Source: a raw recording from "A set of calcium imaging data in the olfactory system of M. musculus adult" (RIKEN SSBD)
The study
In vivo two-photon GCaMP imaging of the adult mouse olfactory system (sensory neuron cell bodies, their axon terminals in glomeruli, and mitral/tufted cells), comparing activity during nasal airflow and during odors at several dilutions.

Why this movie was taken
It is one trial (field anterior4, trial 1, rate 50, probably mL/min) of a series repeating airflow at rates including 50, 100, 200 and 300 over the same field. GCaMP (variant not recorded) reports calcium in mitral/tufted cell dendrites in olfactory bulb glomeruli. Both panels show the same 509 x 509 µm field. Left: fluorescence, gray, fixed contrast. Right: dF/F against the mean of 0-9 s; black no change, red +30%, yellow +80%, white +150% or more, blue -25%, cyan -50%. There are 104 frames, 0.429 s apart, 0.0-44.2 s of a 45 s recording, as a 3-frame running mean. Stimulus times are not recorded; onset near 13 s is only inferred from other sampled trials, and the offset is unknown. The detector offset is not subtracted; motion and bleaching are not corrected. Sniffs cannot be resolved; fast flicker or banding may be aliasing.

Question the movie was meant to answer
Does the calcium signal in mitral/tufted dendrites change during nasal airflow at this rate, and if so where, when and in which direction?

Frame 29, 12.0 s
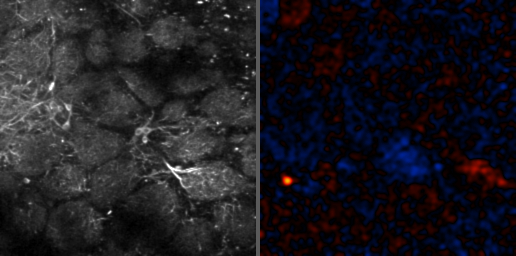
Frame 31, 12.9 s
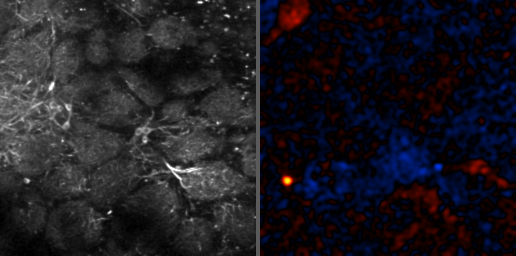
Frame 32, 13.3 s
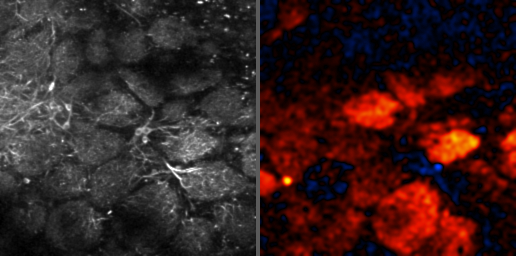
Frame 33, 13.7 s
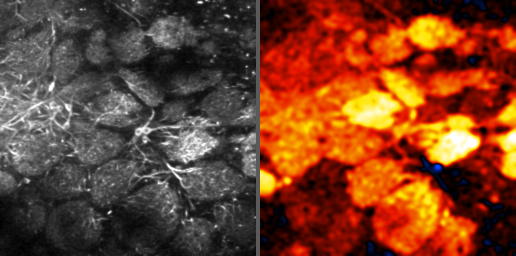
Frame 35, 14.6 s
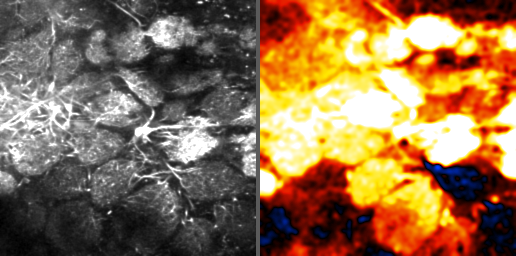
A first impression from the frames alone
One glomerulus leaves a raised state and settles into a low one for the rest of the trial. Seen: the tuft dips as a unit from 14.6 s, reaches about -24% by 18 s, then sinks slowly to nearly -40% after 31 s, without recovering by 44.2 s. The leading tuft next to it clears calcium with a time constant near 0.5 s, so indicator decay cannot set the slow phase. The notes report that this tuft began about twice as bright as in one repeat, where it barely changed, and that in another repeat it fell before onset. Inference: it may have two or more tonic activity states, and an airflow-timed event may sometimes trigger the exit. The fast and slow phases could be two processes, such as abrupt loss of drive followed by waning residual activity. Bleaching and focus change fit poorly because neighbouring glomeruli do not follow and the structures stay in register.

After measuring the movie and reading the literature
Airflow quiets a smell unit whose activity drifts
One smell-processing unit in a mouse's olfactory bulb was unusually bright at the start of one trial, dropped just after air was blown through the nose and kept fading; in four of six trials air lowered it more than its surroundings, but it also dropped once without air, drifted up and rested at in-between levels, so a switch between two fixed states is not shown.

What is untested comes first: there are no no-flow trials, breathing trace or reference channel, and one trial alone starts high, so neither mechanism nor a two-state switch can be tested. All counts below are for one glomerulus in six trials.

The glomerulus really does lose calcium signal in this trial. Its tuft falls from 0.253 to 0.166 (linearised display units) by 17-21 s and to 0.142 at the end; decoded dF/F reaches about -33% in the tuft and -40% in the trunk. The dendrites stay in register and keep their pattern while its gain drops to about a third. Bleaching, focus, display scaling or frame averaging are poor explanations for a loss confined to one glomerulus.

The repeats change the meaning. The tuft is lower after airflow in six of six trials, but beyond the field-wide undershoot in only four of six; in 50_2 and 50_4, which are dimmest before airflow, it moves with the field. Across trials the level after airflow depends on the level before with slope 0.34, against 0.80-1.11 in windows without airflow, so airflow compresses the level toward a floor and this is not regression to the mean. The fast phase is thus mostly a suppression of ongoing activity, not an event unique to this trial.

Ongoing activity also changes by itself. In 50_4 the same dendrites lose about 44% between 6.4 and 12.9 s, before airflow, with a matching map (r 0.86) and negligible drift, although the signal correlates 0.70 with a roughly 2.5% field decline. In 50_3 they rise after airflow. Airflow is not needed for a large fall.

Evidence for two states is weak. Levels from 0.12 to 0.24 are visited continuously; only the start of the present trial lies above a gap at 0.24-0.30. The slow phase passes through intermediate levels and is uneven between branches; part of it was a ring-like structure on the trunk with its own signal. The first reader was right that indicator decay does not set the slow phase, but too strong on neighbours: the bottom-right glomerulus also dips and recovers.

Inferred: a tonically active tuft with slow graded fluctuation, briefly suppressed by airflow; the lasting loss, one of six, may be suppression coinciding with a spontaneous decline. The nearest opened paper, PMC8059884, shows odor-evoked suppression of M/T signals with reduced glutamate; spontaneous changes of mitral firing are also in print (PMC11275187). What is left is dependence on momentary level under airflow without added odor. The source paper was not found.

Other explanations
1. Two tonic states with airflow sometimes triggering exit (about 10%). For: gap between 0.241 and 0.301 in pooled levels; fast falls in 50_1 and 50_4; in 50_1 airflow loss is beyond all no-airflow windows. Against: the level above the gap comes from 1 of 4 trials; below it levels are continuous from 0.12 to 0.24 with stays near 0.15, 0.18 and 0.21; 50_1 passes slowly through 0.21-0.14; mixture BIC keeps improving to 4 components (frames autocorrelated, so weak). Airflow-triggered lasting exit: 1 of 6.
2. Two distinct processes, fast loss of drive then waning residual activity (about 15% as a mechanism beyond the best explanation). For: tau 0.8 s versus about 13 s. Against: seen in 1 of 6; slow part uneven and ring-contaminated.
3. Focus, motion or bleaching (about 3%). For: no reference channel; 50_4 pre-airflow correlation with the field outside the mask 0.70. Against: size (tuft -40% or more, field -2.5%), register, rise in 50_3.
4. Field-wide undershoot after airflow rather than anything special to this tuft (about 5% for the bright trials; sufficient for 50_2 and 50_4). Against: tuft percentile 1-7% in 4 of 6.
5. Haze from the leading tuft fading (under 2%). Against: background is back by 18 s while the tuft stays low.

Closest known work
Nearest opened: PMC8059884 (passages): in vivo M/T glutamate and calcium imaging; suppressive calcium responses nearly always go with reduced glutamate. Same: M/T signals below baseline. Differs: odor, no spontaneous level shifts. Left as new: in one glomerulus, airflow without added odor lowers the signal more when ongoing activity is high (4 of 6 trials beyond the field).
PMC11908152 (opened, passages): awake mouse M/T glomeruli, excitation of some with suppression of others. Differs: odor, no slow drift.
PMC11275187 (opened, passages): mitral cells in slices switch firing pattern spontaneously (about 5%); its reference list names Heyward 2001 on mitral cell membrane bistability (not opened). Differs: slice, no airflow.
PMC7244196 (opened, passages): infra-slow, bistable accessory-bulb mitral cells, visible in glomeruli in awake mice. Differs: accessory bulb, periodic.
PMC3166066 (opened, passages): rat bulb spontaneous activity persists under olfactory-nerve lidocaine. Differs: single units.
PMC5179112 (opened, passages): respiration-linked inhibition of M/T cells. Differs: optogenetic input, spikes.
PMC3610170 (opened, passages): resting glomerular fluorescence higher awake than anesthetized.
PMC3027679 (abstract only): nasal flow rate reshapes odor response in rat.

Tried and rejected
Drift, focus, gain and saturation checks: do not explain the loss. Display and averaging: gamma, unsubtracted offset and clipping change percentages but cannot produce a loss confined to one glomerulus; the 3-frame mean and choice of windows affect fast time constants; the four-second baseline structure of dF/F is avoided by using gray levels. Regression to the mean: rejected. Two-component NMF: second component was mainly the ring-like spot, dropped as evidence for two cells. Mixture model: high cluster comes from one trial. Trunk in 200_1 and 100_4: different plane, dropped. Slow/fast map correlation 0.26: caused by the ring. 'Tuft-specific dip in all six trials': narrowed to 4 of 6.

